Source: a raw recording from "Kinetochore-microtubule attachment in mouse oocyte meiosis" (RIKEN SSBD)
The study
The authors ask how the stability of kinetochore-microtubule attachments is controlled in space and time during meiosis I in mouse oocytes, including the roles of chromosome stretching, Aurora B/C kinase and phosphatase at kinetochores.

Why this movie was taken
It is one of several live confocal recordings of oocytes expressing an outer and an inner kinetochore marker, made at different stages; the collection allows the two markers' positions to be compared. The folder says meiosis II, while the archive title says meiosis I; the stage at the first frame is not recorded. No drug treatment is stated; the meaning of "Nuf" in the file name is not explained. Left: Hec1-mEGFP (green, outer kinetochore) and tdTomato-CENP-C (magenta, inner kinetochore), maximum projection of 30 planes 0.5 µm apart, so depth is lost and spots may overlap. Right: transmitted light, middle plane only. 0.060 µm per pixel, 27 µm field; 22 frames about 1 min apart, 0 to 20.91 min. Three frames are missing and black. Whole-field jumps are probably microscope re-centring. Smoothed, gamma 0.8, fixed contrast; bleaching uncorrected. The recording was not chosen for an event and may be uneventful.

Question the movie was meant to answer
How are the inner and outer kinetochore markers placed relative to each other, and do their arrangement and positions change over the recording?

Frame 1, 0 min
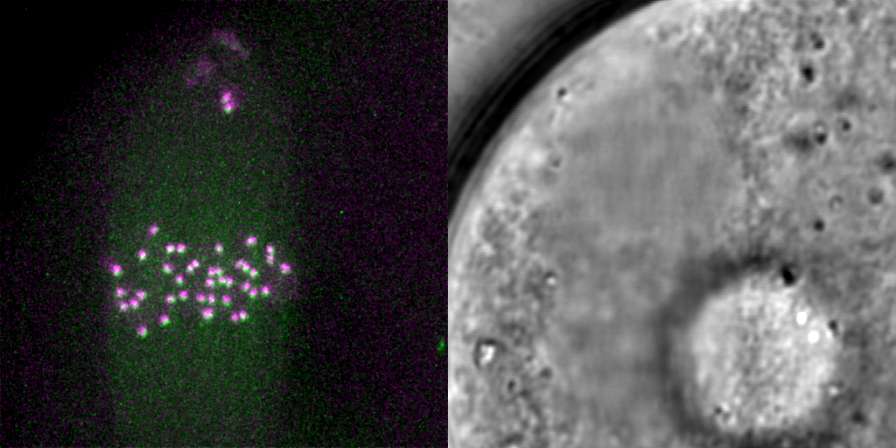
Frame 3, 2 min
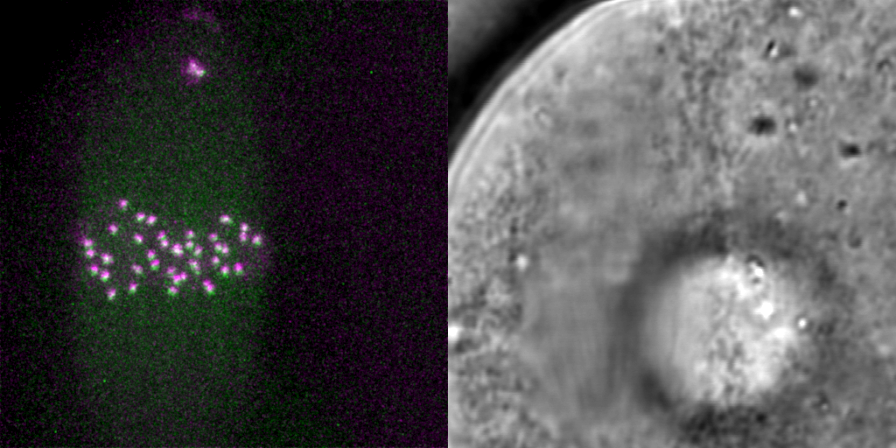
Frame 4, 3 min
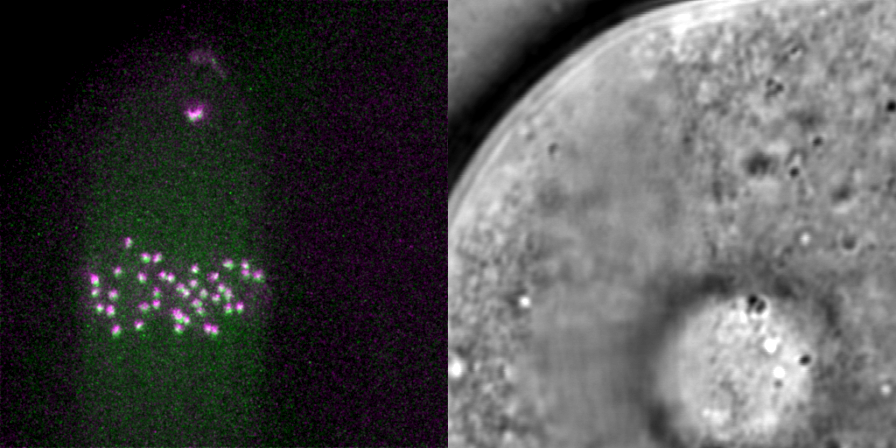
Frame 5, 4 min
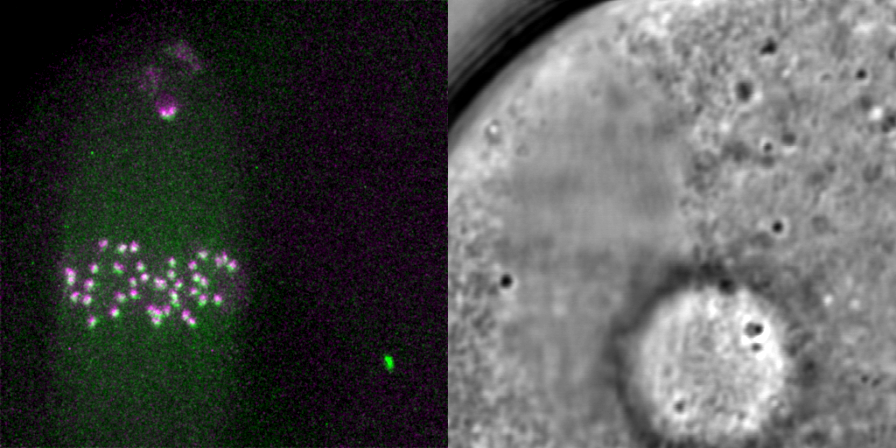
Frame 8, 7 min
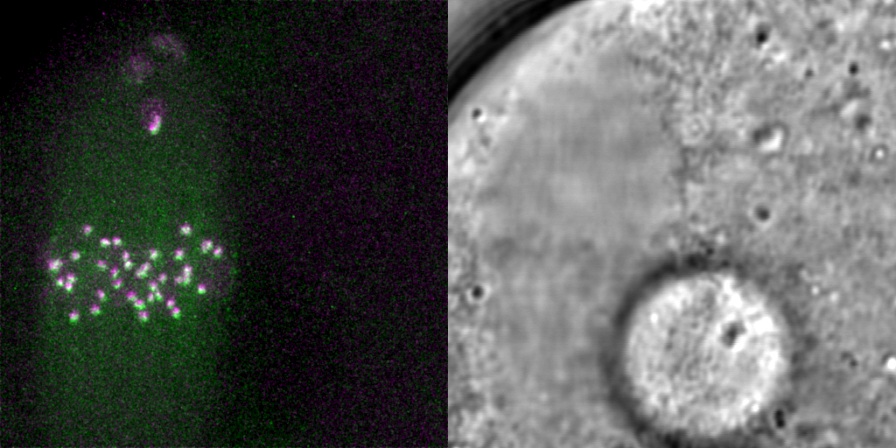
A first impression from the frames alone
A polar chromosome congresses almost a half-spindle without visible sister-kinetochore stretch. Frames: the doublet starts about 10 µm from the band centre and ends about 3 µm away. Its spots stay about 0.5–0.75 µm apart throughout, while the diffuse CENP-C at the pole stays behind. Known: sister kinetochores at metaphase II in other mouse oocytes stand about 1.6 µm apart, and unstretched ones are much closer (PMC6680117). Inference: it moves before biorientation, by lateral gliding or by pulling from the far pole. That would be a rescue route for a late chromosome in an otherwise aligned oocyte spindle.

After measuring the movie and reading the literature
Straggler chromosome nears plate with sisters close together
In one of four mouse egg cells filmed, a single late chromosome moved about 7.4 µm from one end of the spindle towards the aligned chromosomes in 21 minutes while its two attachment points stayed close together in the flattened image; what pulled it was not tested.

What could not be tested comes first. Whether this chromosome was bioriented needs 3D spacing and labelled microtubules; the motor needs an inhibitor. None is available. The claim rests on one event in 1 of 4 MII movies.

What is seen: a close kinetochore pair starts near a spindle pole while nearly all other kinetochores lie in a band at the equator. Over 21 min its distance from band centre falls from 10.7 to about 3.3 µm, slowly, then at about 0.57 µm/min, then slowing to a stall at the band's edge. It is not seen to join. Material at the pole stays 12-13 µm from the band in 13 of 13 measured frames while the pair moves from 2 to 9 µm away from it, so drift and spindle shortening are excluded.

The two spots are under 0.8 µm apart in 19 of 19 frames, rising slightly from 0.52 to 0.66 µm. The control is supportive but not strong. Pooled band spots show excess axial pairs at 1.4-2.4 µm in 4 of 4 MII movies, yet only 2 of 10 single frames are significant. Among the 12 of 38 band spots that could be linked, no pair stayed as close throughout (0 of 66). Published MII spacing is 0.5 µm unstretched and 1.6 µm at metaphase.

Could the maximum projection produce this? It could produce the short spacing if the pair stayed tilted by 63-74 degrees in every frame, which is unlikely but open; it could not produce the movement. Pooling frames inflates the control's p-value, and averaging makes the haze look cleaner than its frames.

That haze, probably chromatin, lies poleward in 6 of 6 fast-phase frames but 2 of 5 early ones. It suggests that kinetochores lead. Gliding, far-pole pulling, merotelic attachment and weak early biorientation all remain.

The nearest paper opened, PMC6680117, already follows mouse MII chromosomes to the poles and back, with close sisters near poles. PMC11442388 shows single chromatids congressing in MII, and human polar chromosomes show a similar slow-then-fast approach. What is left is a pair near the spindle axis without full stretch for 8 late frames; but it was nearly axial in frames 1-2 too, so this is a lead only. The source paper could not be found; its record reports no such event.

Verdict: movement and close projected spacing confirmed in this oocyte; congression without full stretch likely; 'before biorientation', mechanism and rescue untested; a new case of known behaviour.

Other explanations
1. Full stretch hidden by tilt (about 0.12). For: maximum projection; the axis swings in the image early, easy for a tilted pair. Against: 1.6 µm would need 63-74 degrees of tilt in every frame. Not testable without z.
2. Partial or early biorientation at low tension (about 0.25; overlaps the best explanation). For: spacing 0.52 to 0.66 µm, late axis within about 20 degrees of the spindle; in human cells congression comes with rising spacing and end-on attachment. Against: spacing levels off far below the band excess. No tubulin to decide.
3. Meiosis I bivalent or univalent (about 0.07). For: archive title. Against: folder label; the MI movies show bivalents with well-separated kinetochores.
4. Two single chromatids moving together (about 0.06). For: cohesion is not labelled; doublet brightness is not uniform: one Hec1 spot is low early (124 against 179±27; 119 against 183±24) and CENP-C is low late (128 and 134 against 161±14). Against: together in 19 of 19 frames.
5. Drift, re-centring or spindle shortening (under 0.03). Against: landmark constant in 13 of 13 measured frames.
6. Arm ejection as the only driver (about 0.12). For: early haze is not consistently poleward (2 of 5 frames). Against: haze poleward in 6 of 6 fast-phase frames; no chromatin marker.

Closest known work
Nearest, opened: PMC6680117, live 3D tracking in mouse MII. Same: a few prometaphase II chromosomes go up to 15 µm from centre and return; distant ones reach 1 µm/min; spacing rises from 0.5±0.1 to 1.6±0.2 µm; pole-near chromosomes are syntelic with small spacing, merotelic/lateral ones scattered with variable spacing; one distant chromosome's spacing and orientation are plotted (EV1F, not seen). Differs: it describes stretch as coupled to axial orientation. Left as new: one 1-min record of a pair roughly along the spindle axis for 8 late frames at about 0.66 µm projected, plus a trailing haze; this is weak, since it is one projected event.
PMC11442388 (opened): in Sycp3-null MII, single chromatids congress, so sister biorientation is not required.
PMC12540835 (opened, passages): human polar chromosomes congress slow then fast with rising spacing and reorientation; argues for end-on attachment.
PMC5372006 (opened, passages): review of lateral CENP-E congression and polar ejection.
PMC4282051 (abstract in search only): two congression pathways.

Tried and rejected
Hec1-CENP-C offset as a readout of the pole faced: raw channel shift about 1.7 px, residual only 0.07 µm, negative in frames 16 and 22, confounded by movement between channels. Outward sister offset (0.69±0.24 px) is too noisy to show biorientation. Haze in frames 15-22 is contaminated by band spots and not used. Single-bin pair histograms were replaced by shuffle tests; the single-frame version is mostly not significant. Complete linking of band spots failed (12 of 38). My earlier statement that the axis turns axial during travel was narrowed, since frames 1-2 are already within about 20 degrees. My earlier statement that doublet spots match band brightness was narrowed, since several are about 2 SD low. The first reader's 'CENP-C left behind' is better read as pole material, as similar patches lie at poles in 4 of 4 MII movies. Searches found no report of axial alignment before stretch, in open-access titles and abstracts only.

